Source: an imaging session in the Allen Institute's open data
# A motor cortex neuron that switches on in one trial and fades while it is being rewarded

When a mouse is paid in water for the activity of one cortical neuron, that neuron usually becomes more active over tens of trials. The neuron in this session did nearly the opposite. It reached full strength on the second trial and then faded, although every trial was rewarded. Seven minutes in, it returned to full strength in a single trial and faded again. It was already almost quiet when the water was briefly shut off, and it partly recovered when the water came back.

Both abrupt rises came seconds after a burst in the surrounding cells, although most such bursts led to nothing. Another cell, which answered the start cue, was weak during these two surges and strengthened as they wore off. This patch of cortex appears to keep a stable set of roles for its cells, while the strength with which some of them play their roles swings several-fold within a minute or two.

## The circuit and the experiment

Layer 2/3 of motor cortex combines sensory and long-range inputs with local excitation, and drives the deeper cells that send commands out of cortex. A brain-computer interface makes one of its cells, the conditioned neuron, the direct cause of reward. Daie and colleagues (2026, bioRxiv preprint) found that mice in this task raise that neuron's activity within minutes, more than that of surrounding cells, and that local connections change as they learn.

Here 19 hand-picked cells were followed about 19 times a second, 125 µm deep in the primary motor cortex of a head-fixed, three-month-old female mouse. They lay in one field about 0.8 mm across, and I call the 18 unconditioned cells neighbours. The mouse carried the red calcium indicator jRGECO1a under the Thy1 promoter, which labels mainly excitatory pyramidal neurons (Dana and colleagues, 2018, PLoS One). These are therefore probably pyramidal cells near the top of layer 2/3. The mouse was also bred for genetic access to noradrenaline neurons, but nothing here identifies a signal from them.

Each trial began with a water port withdrawing and a tone sounding, together the cue. Whenever the conditioned neuron's fluorescence exceeded a threshold, the port stepped toward the mouth. If it arrived within 10 seconds, a lick released water. The next trial waited until the neuron was quiet.

The session contained two useful departures from routine. For the first 86 trials, while several cells were tried in turn, the interface was evidently not driving the port, so the mouse heard cues and, with one exception, received nothing. It then worked for 135 trials over 18 minutes, numbered from 1 below; the last was cut short. On trials 89 to 100 the port still moved but the water valve stayed shut.

Response sizes are percentages above a cell's resting fluorescence. All measurements come from this one session, and the mouse's earlier training is unknown.

## 1. The conditioned neuron twice rises in a step and declines gradually

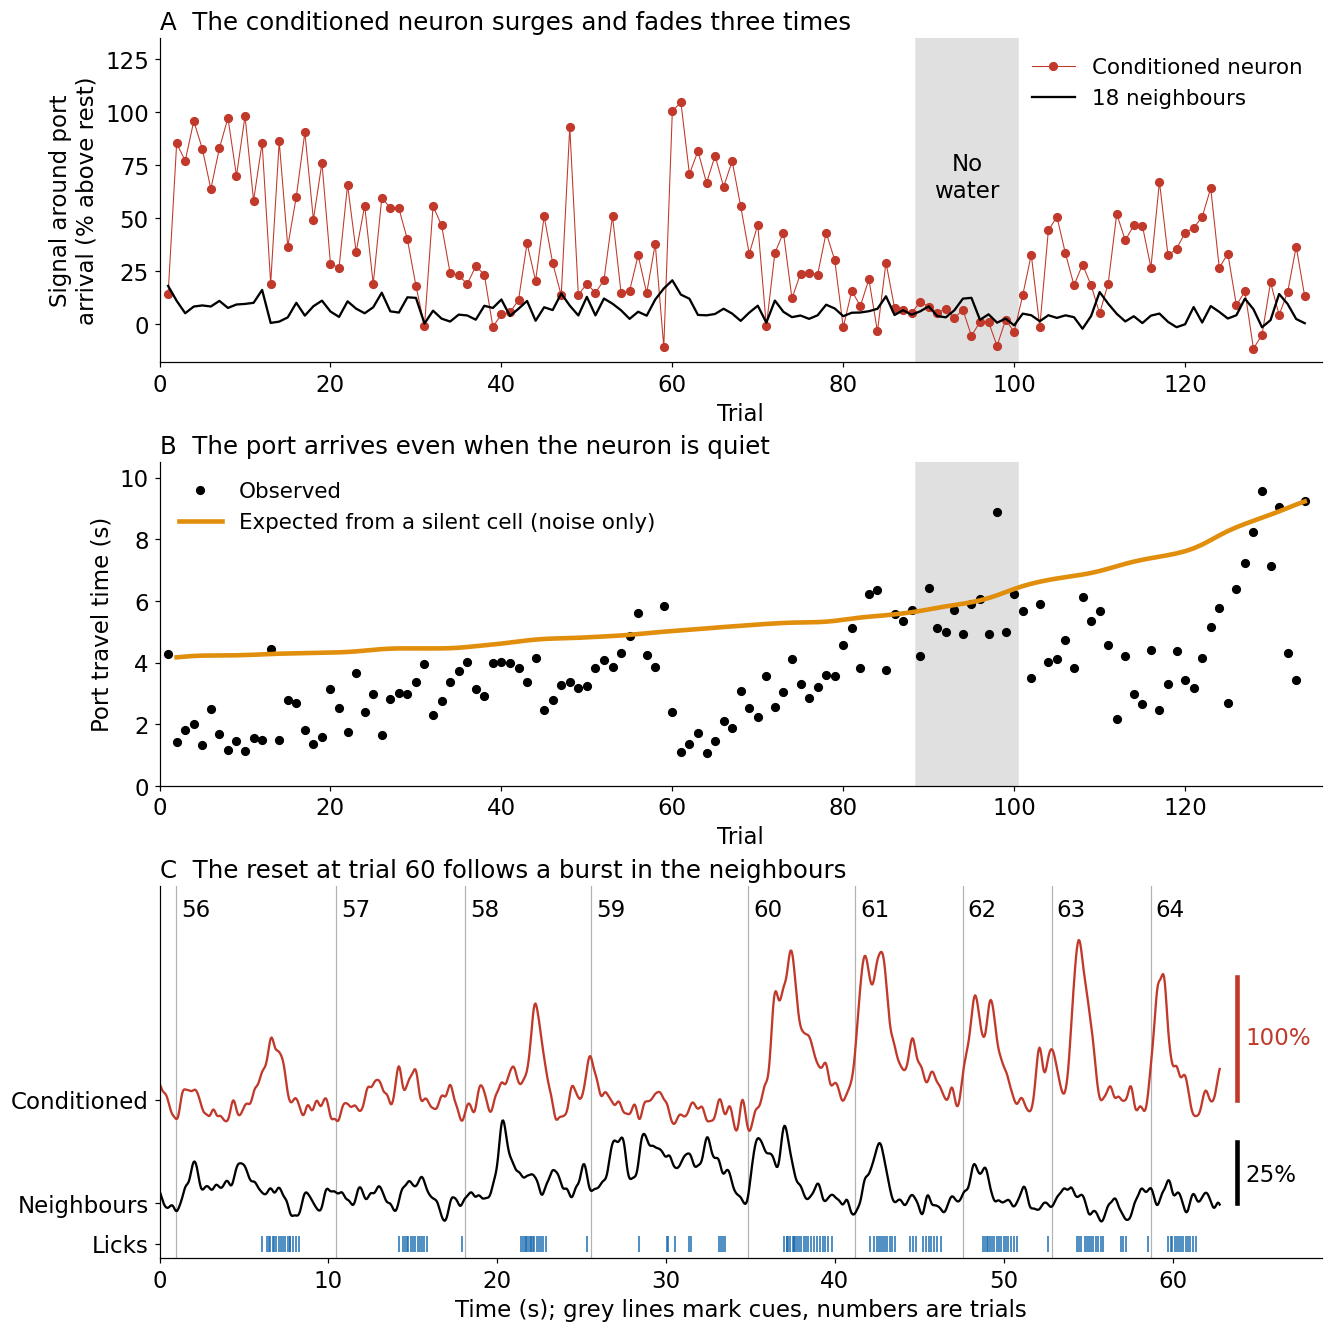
While the interface was idle, the conditioned neuron ignored the cue: its change over the following seconds was 0 ± 2%. On the first working trial it reached only 14% around the port's arrival, meaning from one second before to half a second after. On trials 2 to 11 it averaged 81%, about half of which persisted between trials, and it brought the port in within a median of 1.5 seconds (panels A and B).

By trials 50 to 57, after one isolated full-sized response on trial 48, the response had sunk to 23% and the journey took 4.2 seconds. On trial 59 there was no response at all. On trial 60 it was 101%, and over trials 60 to 67 it again averaged 81%. This second surge halved in about seven trials, or 40 seconds (95% interval, 5 to 17 trials), and was down to 12% by trials 79 to 88. The threshold did not change at the reset or during that decline.

The reset was largely private to this cell. It gained 58 percentage points, whereas the typical neighbour gained one or two and the most affected gained 17. That argues against a general brightening of the tissue. Bleaching cannot explain a response that returns in full. Brain motion, sampled once a second, accounted for about 5% of the variance in the neuron's signal, and the brain's position at arrival was similar in strong and weak periods.

The neuron's strength had a long memory. Its response correlated with that on the previous trial at 0.55, and with that five trials earlier at 0.48; shuffled trial orders rarely exceeded 0.17. The correlation was gone by 20 trials. Once recent strength was allowed for, a slow trial did not predict a stronger response on the next.

A step within one trial followed by a slow slide suggests a change of state, such as posture, effort or arousal, that turns up an existing input. Gradual strengthening of synapses by reward would more naturally produce the reverse shape.

## 2. The neuron could fall silent without losing the reward

The port arrived on all 134 completed trials, which looks like mastery. However, the threshold lay only 2% above the neuron's resting fluorescence at the start, and 20% above it at the end as the cell dimmed. Measurement noise in a single image was about 24% of the resting level. Noise alone therefore kept nudging the port forward.

A simulated silent cell with the same noise brought the port in on roughly 90 to 99% of trials, depending on the resting level assumed. It needed about four seconds early in the session and nine at the end (panel B above). The real neuron confirmed this during the 12 dry trials. Its response averaged 2%, yet the port arrived every time, in a median of 5.4 seconds.

Real activity bought speed. The neuron beat the range expected from noise on 85 of 133 trials. In the second surge the mouse earned 10.6 rewards a minute, against 6.9 after the fade. The first surge brought no such gain. The neuron stayed active between trials, which delayed the next cue, and the mouse earned 7.4 rewards a minute compared with 7.6 once the response had faded.

Because water came with or without the activity, little may have held the circuit in its more active state. That is a guess: a stricter threshold was never tried on this cell, and the second surge faded quickly even though it raised the reward rate by half.

## 3. Bursts in the neighbours precede both abrupt rises, but usually lead to nothing

Three times while the interface was working, the neighbours became strongly active together. Averaged over three seconds, their signal reached 22 to 28%, against a usual 3%, and 11 or 12 of the 18 cells rose well above their normal range. The conditioned neuron stayed between −5% and 12% during these events.

The first burst came as the port began its first driven approach, just before the first earned reward, either of which could itself have roused the neuron. The second came on trial 59 (panel C above), when licking broke into scattered contacts and the brain shifted by about 2 µm, suggesting that the mouse moved. Each was followed on the very next trial by a full-sized response in the conditioned neuron.

The third burst came during the dry trials and revived nothing. Of the six next-largest, only the one at the return of water was followed by a lasting rise, though another preceded the isolated response on trial 48. Overall, the neighbours' activity on one trial did not predict the conditioned neuron's response on the next.

Nine more large bursts, of 21 to 26%, occurred while the interface was idle. After six the neuron stayed at rest. After the other three it averaged 14 to 36% for the next 25 seconds. The strongest episode began when the port was briefly brought within reach, with no water recorded, and no neighbour shared it. The cell could therefore switch on while it controlled nothing.

My guess is that large bursts mark a startle or a shift of the body, after which the mouse sometimes settles into a state that favours this cell. Noradrenaline is one candidate for such a reset. Axons from the locus coeruleus, its main source, respond in motor cortex to unexpected events and to the onset of locomotion (Jordan and Keller, 2023, eLife). So few examples cannot establish a cause, and a simple change of posture would fit equally well.

## 4. The conditioned neuron peaks at the port's arrival, largely because it causes it

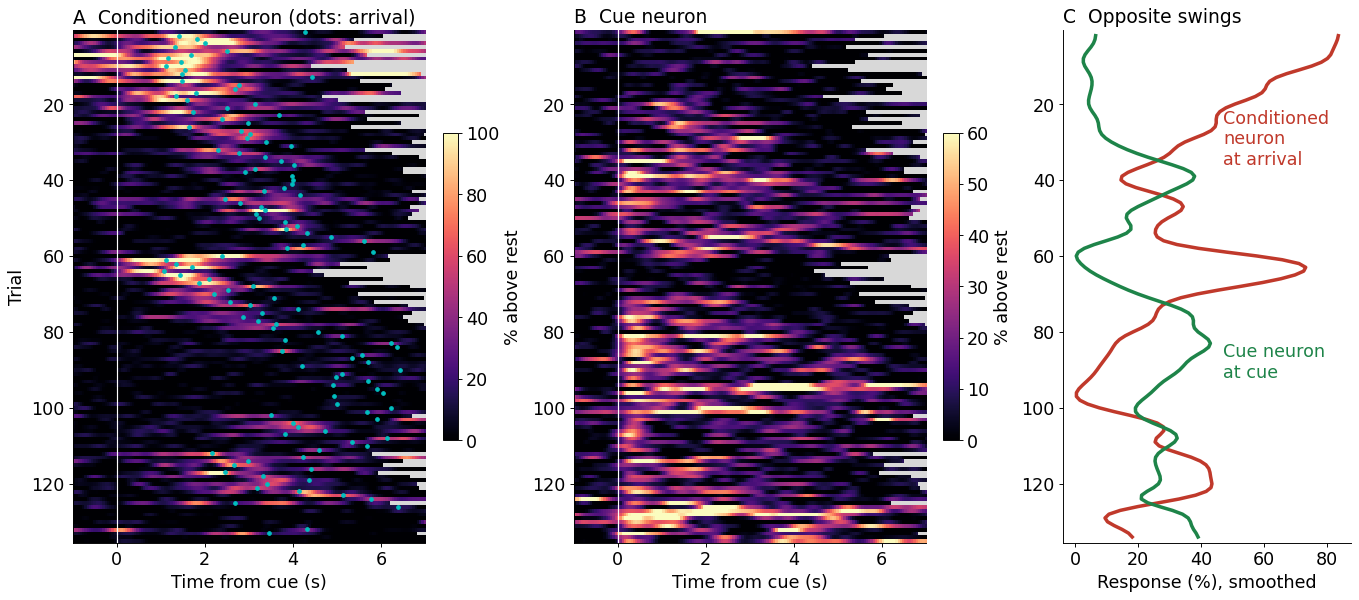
The neuron's activity moved with the port's arrival (panel A; grey marks time belonging to the next trial). It peaked 1.5 seconds after the cue on the fastest trials and 3.8 seconds after it on trials that took about four. On average it passed half its peak 0.75 seconds before arrival, and fell back through that level 0.6 seconds afterwards. The tongue first touched the port about 0.3 seconds before arrival, so the neuron was rising before contact and falling while the mouse still drank.

Most of this timing is built in, because a rise in the neuron tends to finish the journey. When the same activity drove a simulated port from random starting times, it still peaked at arrival, with a similar rise and about 70% of the size. The quiet that followed was not built in: 4% from 1.5 to 3 seconds after arrival, against 11% in the simulation. Nor were the surges. Averaged over whole trials, the signal was 44% in the first surge, 5% after it, 32% in the second and 4% after that.

Licking does not explain the reset. The mouse made about 16 licks per trial both before and after trial 60, while the neuron's response more than tripled. The single reward given while the interface was idle drew 18 licks and no response.

The cell may receive some input related to preparing to reach the port, or to sensing it draw near. With its recent activity allowed for, each of the port's eight or nine steps predicted about one percentage point more signal. That would close a weak positive feedback loop: a nearer port excites the cell, and the cell pulls the port nearer. Paw, whisker and non-contact tongue movements were not measured, so the input remains unidentified.

## 5. A cue neuron swings the opposite way

The neighbour with the strongest cue response rose by 21% on average and peaked about a quarter of a second after the tone. Unlike the conditioned neuron, it had already answered the cue while the interface was idle, by 12%.

Its response was far from fixed (panels B and C above). It was 4% during the first surge, on trials 2 to 19, and grew to 25% on trials 32 to 57. It dropped to 7% on trials 60 to 70, then climbed to 38% on trials 71 to 88. The cue was the same throughout.

This cell's response correlated at −0.44 with the conditioned neuron's strength over the surrounding six trials. Removing the session-long trend left −0.32, stronger than any of the 18 neighbours produced when the trial sequences were shifted against each other. The relation also survived allowing for the time since the previous cue, which argues against simple adaptation to closely spaced tones.

The opposition has limits. Within single trials it was weak and not reliable once the choice among 18 cells was allowed for. The cue neuron also kept responding through a third, smaller surge late in the session. One cell suppressing the other through local inhibitory neurons is therefore a poor explanation. More probably both follow one slow variable, which in one state favours a reaction to the cue and in the other favours the conditioned neuron.

## 6. Without water, licking stops and the neighbours flare briefly

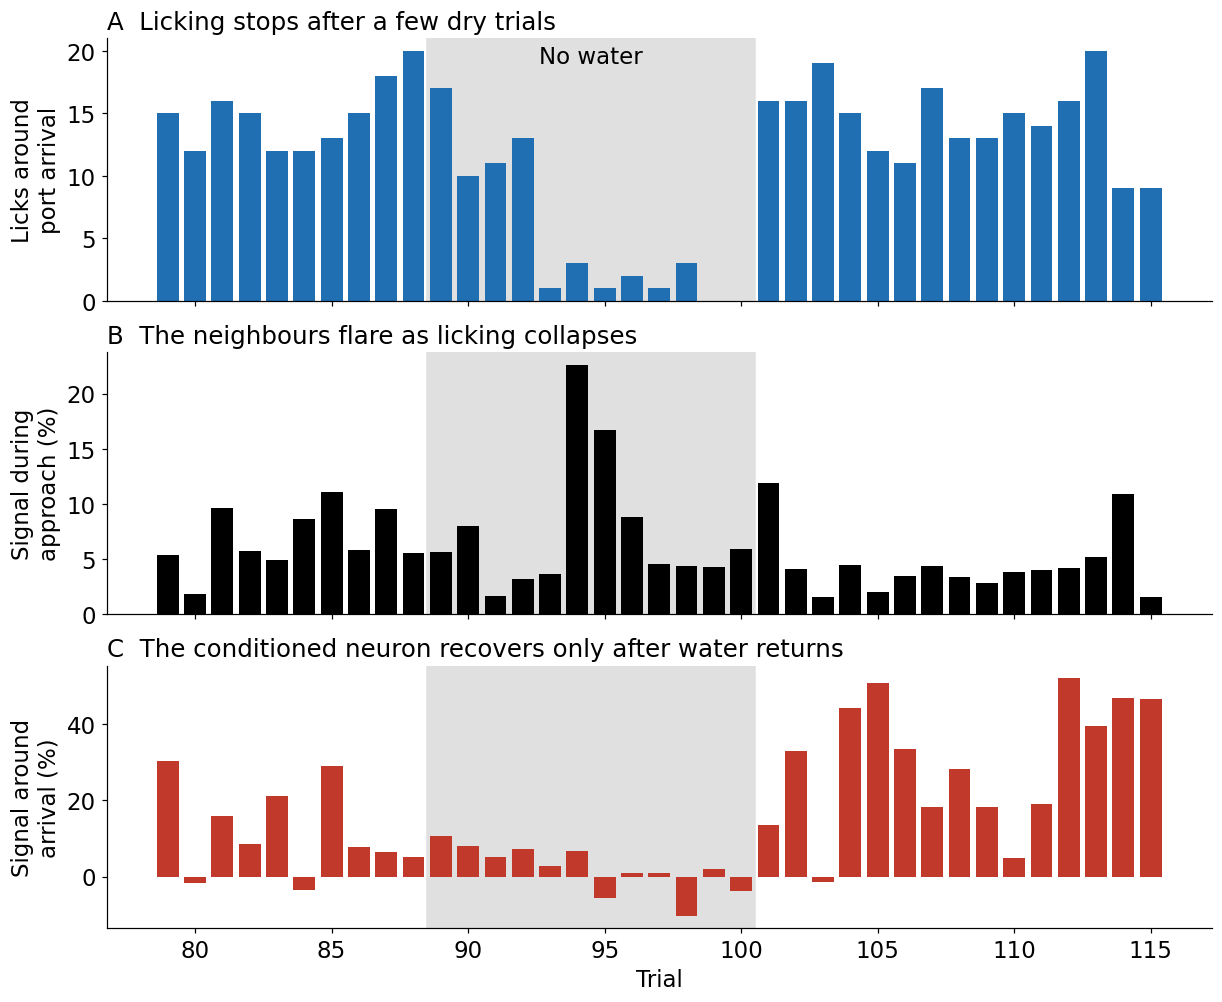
When the water stopped, the mouse kept licking for four trials, with 10 to 17 licks around each arrival. On the fifth it licked late, and from then on it made no more than three licks per arrival. On the last two dry trials it ignored the port when it arrived (panel A).

The neighbours did not flare at the first missing reward. On the sixth and seventh dry trials their activity during the approach rose to 20%, from 7% before the water stopped; on the other ten it averaged 5% (panel B). This was the third large burst. Its delay fits a change in the animal's behaviour, perhaps agitation on giving up, better than a signal of each missing drop.

The conditioned neuron averaged 2% across the dry trials and 26% over the next twelve (panel C). This third surge built up more slowly than the others and averaged 35% over trials 101 to 125, before dropping to 11%.

The neuron had already sunk to 7% on the last three rewarded trials, so withdrawal cannot be blamed for most of its silence. Its recovery argues against steadily growing satiety, and may reflect the mouse re-engaging with the port. However, the cell had also recovered on trial 60 with no change in water. There was only one dry period, and licking resumed just before the first recorded drop, so the mouse may have had some unrecorded prompt.

## 7. The neighbours keep their roles, and a handful reveal the phase of the trial

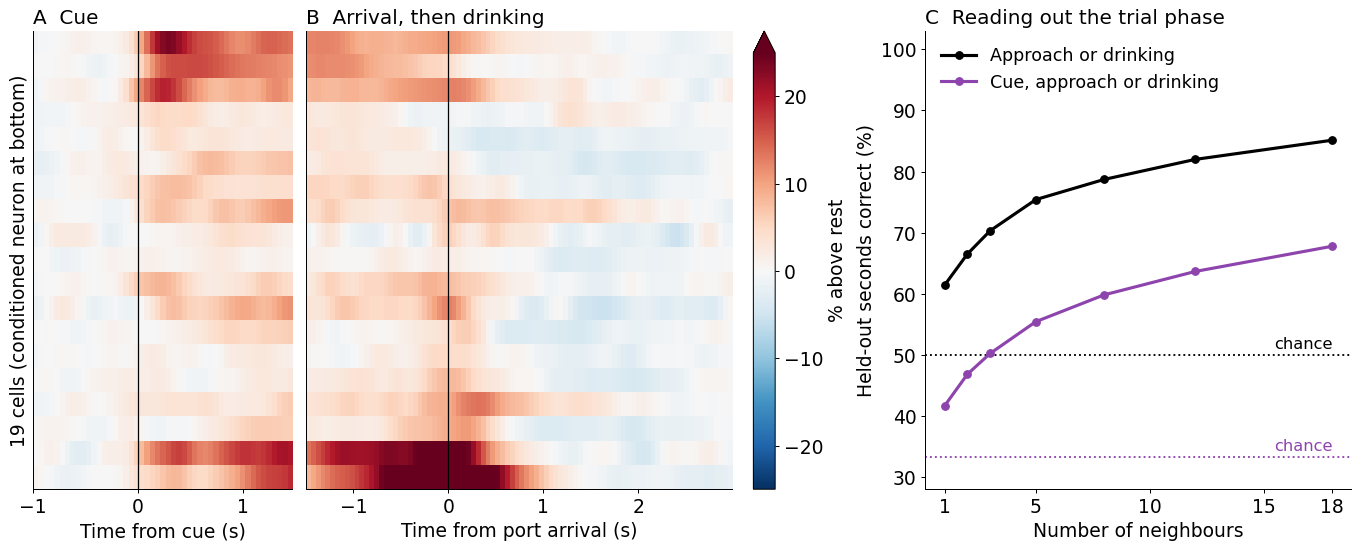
Beneath these swings lay a steady pattern (panels A and B). Ten of the 19 cells rose reliably at the cue. The three strongest rose by 15 to 21% and were halfway there within about 0.15 seconds of the tone, possibly helped by the port's withdrawal just before it. Eleven cells were raised around arrival, and the neighbours most active at the cue tended to be the most active late in the approach (correlation 0.70). Sixteen cells were more active during the approach than during drinking, and none showed the reverse.

The neighbours' mean signal fell from 6.5% during the approach to resting level during drinking, and it dropped on 119 of 121 rewarded trials. It also fell after arrival on the late dry trials, with almost no licking. The decline therefore probably reflects the end of an input tied to waiting for the port, more than suppression by water.

Some of this common pattern may come from the surrounding mesh of axons and dendrites, whose light mixes with each cell's own. After the shared signal was removed, only four cells kept a clear cue response. The conditioned neuron kept about nine-tenths of its arrival response.

Each cell's time course was about as similar between the two halves of the session (median correlation 0.68) as between alternate trials (0.73). Much of that is the common pattern, since different cells correlated at 0.48. Without the shared signal, each cell still resembled itself (0.47) and not the others (0.05).

On held-out trials, one second of activity in a random neighbour distinguished approach from drinking 61% of the time, where chance is 50% (panel C). Five neighbours reached 75% and all 18 reached 85%. The best single neighbour scored 79%, above the conditioned neuron's 73%. A readout fitted to the first half of the session still scored 81% in the second.

The neighbours' simple average did nearly as well on that two-way question, at 81%. Separating cue, late approach and drinking benefited more from knowing which cells were active: 68% correct, against 54% from the average and 33% by chance.

## What this suggests about the circuit

In this mouse, the sampled cells followed a dependable cycle: largely overlapping groups were active at the cue and through the approach, then fell quiet during drinking. On top of that cycle, two cells gained or lost most of their response over tens of trials, and one regained it in seconds.

The session does not show that the mouse learned to control its neuron. It shows that a neuron can look fully trained by the second trial and untrained a few minutes later, with no change in success rate. A plausible reading is that changes of state supply large variations in a cell's activity, and that lasting learning requires reward to favour some of those variations strongly. Here activity changed how soon water came but never whether it came, and each surge died away.

